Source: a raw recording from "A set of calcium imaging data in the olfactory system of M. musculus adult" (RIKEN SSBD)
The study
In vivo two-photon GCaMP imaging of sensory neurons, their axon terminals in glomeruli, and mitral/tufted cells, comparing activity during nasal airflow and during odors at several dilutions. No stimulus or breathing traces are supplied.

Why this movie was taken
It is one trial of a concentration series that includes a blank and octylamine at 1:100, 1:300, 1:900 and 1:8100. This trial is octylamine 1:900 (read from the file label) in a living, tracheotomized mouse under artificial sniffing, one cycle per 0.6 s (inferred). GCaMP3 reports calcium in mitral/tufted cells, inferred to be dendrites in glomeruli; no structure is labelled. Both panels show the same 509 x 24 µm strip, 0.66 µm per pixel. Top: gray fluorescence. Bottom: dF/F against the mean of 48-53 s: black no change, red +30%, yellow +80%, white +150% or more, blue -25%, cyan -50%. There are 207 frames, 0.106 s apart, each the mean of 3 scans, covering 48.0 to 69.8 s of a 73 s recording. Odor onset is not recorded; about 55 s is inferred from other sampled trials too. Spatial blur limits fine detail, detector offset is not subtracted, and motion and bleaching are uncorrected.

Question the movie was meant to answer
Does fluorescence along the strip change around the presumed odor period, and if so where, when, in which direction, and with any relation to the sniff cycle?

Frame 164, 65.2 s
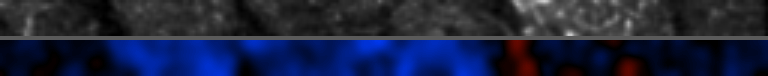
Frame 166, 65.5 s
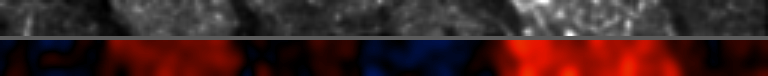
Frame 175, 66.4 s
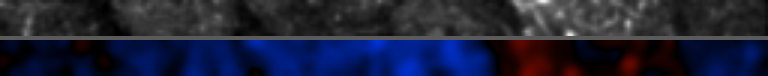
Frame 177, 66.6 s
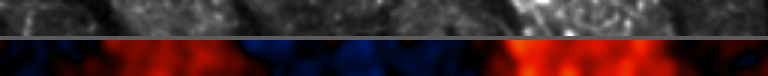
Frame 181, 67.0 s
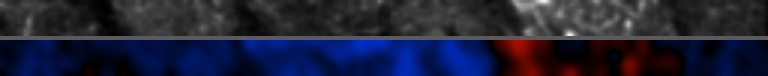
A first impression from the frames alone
A second, post-response gain appears in two glomeruli whose earlier sustained responses had opposite signs. Seen: the brightest glomerulus drains to about baseline at 65.2 s, then gains again, with peaks from +24% to +33-36% and troughs from about 0 to +7-10%. The formerly suppressed glomerulus gains over the same seconds, while the middle one sinks. The gain levels off but has not decayed by 69.8 s. These are also the two glomeruli with the largest first-sniff responses, although one was later raised and the other suppressed. Inference: shared early excitation predicts the after-effect better than the sign of the sustained response. That points to sensory input, for example octylamine slowly leaving the mucosa or tubing, or to a post-odor change in airflow gain. Network rebound alone would not obviously raise a glomerulus that had not been suppressed. The notes report the gain in the 1:300 and 1:8100 trials but not in the blank.

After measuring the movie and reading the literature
Two glomeruli brighten again after an odor
After the presumed end of an amine odor, two spots in a mouse's smell center became brighter and more strongly driven by each artificial sniff; one did so in all four odor trials and the other only in the three where it had first been suppressed, and the cause, including leftover odor, is untested.

The cause could not be tested: no odor or breathing trace, no pause of sniffing, no reference dye, no recorded trial order, one mouse, one strip, one trial per dilution.

What is seen. Every glomerulus follows the 0.6 s artificial sniff at rest. In the 1:900 trial the brightest glomerulus (G5) falls to its starting level near 65 s and climbs again to +21 points at 67-69.8 s; the formerly suppressed G2 ends at +10 and G3 at -8. Pre-odor drift is at most 3.8 points. Sniff amplitude rises in G5 and G2 and falls in G3 and G6. Lateral shifts are about 0.1 um, borders are sharp, and the gray panel agrees.

Could processing make it? Three-scan averaging gives under six samples per sniff, so single peaks and troughs are imprecise; means and fitted amplitudes are safer. Blur cannot give opposite signs with sharp borders. Normalizing each trial to its own baseline hides resting differences and, with offset left in, shrinks percentages. The excerpt ends at 69.8 s, so decay is unknown. Axial motion was not measured.

Counts. G5 gains in 4 of 4 octylamine trials and 0 of 1 blank, but its dip and regain is clear only in 1:900 and 1:300. G2 gains in 3 of 3 octylamine trials with suppression and 0 of 1 without.

The proposed link to early excitation is a tendency, not a rule. First response and late gain correlate within trials (mean rho 0.63, p 0.004; without G5 0.45, p 0.03), but not reliably once G2 is also removed (0.35, p 0.13), and the top two agree in 1 of 4 trials. Suppression followed by gain fits G2 better, though G3 in 1:100 was suppressed and sank, and G1 in 1:300 gained without suppression.

G5 also starts high in three trials: 1.37-1.48 relative to neighbors against 0.97-1.01 in the blank and 1:8100, with sniff modulation of 15-18% against 6.5-7.4%. This would suit carry-over if trials ran from dilute to strong. Image drift supports 1:8100, then 1:900, then 1:300; file numbering and the likeness of blank to 1:100 speak against, and G1 and G2 do not carry over. I hold it at 0.45.

Residual octylamine is a serious rival: the nominal blank excites G4 and G5, and another amine adsorbs in an olfactometer, although G5 falls after the blank response. Slow tails after odor are known (PMC8059884). New here, if anything, is the trough and regain with opposite sniff-amplitude changes among neighbors. The likely source paper could not be opened.

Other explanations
1. Shared early excitation predicts the after-effect (first reader). For: within-trial rank correlation of first response with late gain averages 0.63 (permutation p 0.004) and 0.45 without G5 (p 0.03); within 1:900 rho 0.83. Against: without G5 and G2 it is 0.35 (p 0.13), and for sniff amplitude without G5 0.20 (p 0.20); the two largest first responses are the two largest gains in 1 of 4 trials only. 1:8100 G4 and G6 had large first responses (78, 62) and late gain 0.8 and 0.2; 1:100 G2 had 42 and gained 0.7. A weak tendency, not a rule; 0.25.

2. Residual octylamine drives both glomeruli. For: gain is sniff-locked; the nominal blank evokes responses in G4 and G5 at odor time, so the line may be contaminated; trimethylamine, another amine, is adsorbed in an olfactometer and partly released. Against: the blank response in G5 is followed by a fall, not a gain; G2 in odor is excited and then suppressed; no residue measured. 0.35 for both, about 0.5 for G5.

3. Network-generated persistent discharge. Would fit the G5 after-response; not separable from 2. About 0.25 for G5.

4. Uniform airflow gain change. Against: amplitude rises in G2 and G5 and falls in G3 and G6 together. 0.05. A redistribution of airflow in the nose is not excluded.

5. Axial drift, bleaching, display scaling. Against: flat or falling blank, sharp borders, opposite signs, tiny lateral shifts, same result in gray panel. 0.03.

6. Between-trial G5 difference is depth or alignment. For: images differ (blank versus 1:900 correlation 0.91; 1:100 displaced about 4 px). Against: it survives dark subtraction, and sniff amplitude agrees. 0.2.

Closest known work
Nearest paper opened: PMC8059884 (passages), glutamate on M/T dendrites in mice, with some responses showing prolonged increases that return slowly to baseline after odorant offset. Same: slow, glomerulus-dependent tails after odor. What is left as new: the trough and regain, its sniff-locking with opposite changes in neighbors, and a late gain in a glomerulus that had been suppressed.
Closer by title but not opened: Matsumoto et al. 2009, odor-induced persistent discharge of mitral cells; Patterson, Lagier and Carleton 2013 (PMC3761593, not in the open collection), odor afterimage; Balu and Strowbridge 2007, rebound discharges in mitral cells. All seen only in that reference list; they may already cover most of this.
PMC4585128 (passages opened): 30 s odor lowers later glomerular responses for minutes. Same: minutes-long after-effect. Differs: opposite sign, evoked responses rather than resting drive.
PMC13116878 (passages opened): basal glomerular activity driven by airflow and slightly by ambient odor. Same: glomerulus-specific airflow drive. Differs: stable over days, small effect of long odor.
PMC9352350 (passages opened): amine-selective dorsal glomeruli; equipment washed to limit adsorption and inter-trial contamination.
PMC3715246 (passages opened): trimethylamine adsorption and partial recovery in an olfactometer. Differs: equipment only, not octylamine.

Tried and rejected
Uniform airflow gain change (opposite amplitude changes). Sign of sustained response as predictor (pooled rho 0.25). First response as a general rule: my first version called it failed; the within-trial permutation test shows a tendency that fades without G5 and G2. Carry-over in all glomeruli: fails for G1 and G2. My statement that other glomeruli barely differ at rest was too strong: resting sniff modulation from blank to 1:100 is G4 15.2 to 11.2, G6 10.5 to 7.8, G3 13.0 to 10.4, G2 22.9 to 20.6; these fall while G5 rises. Lateral motion, repeated frames, saturation. First registration script failed on a library argument, rerun in a check. File _5 not available.

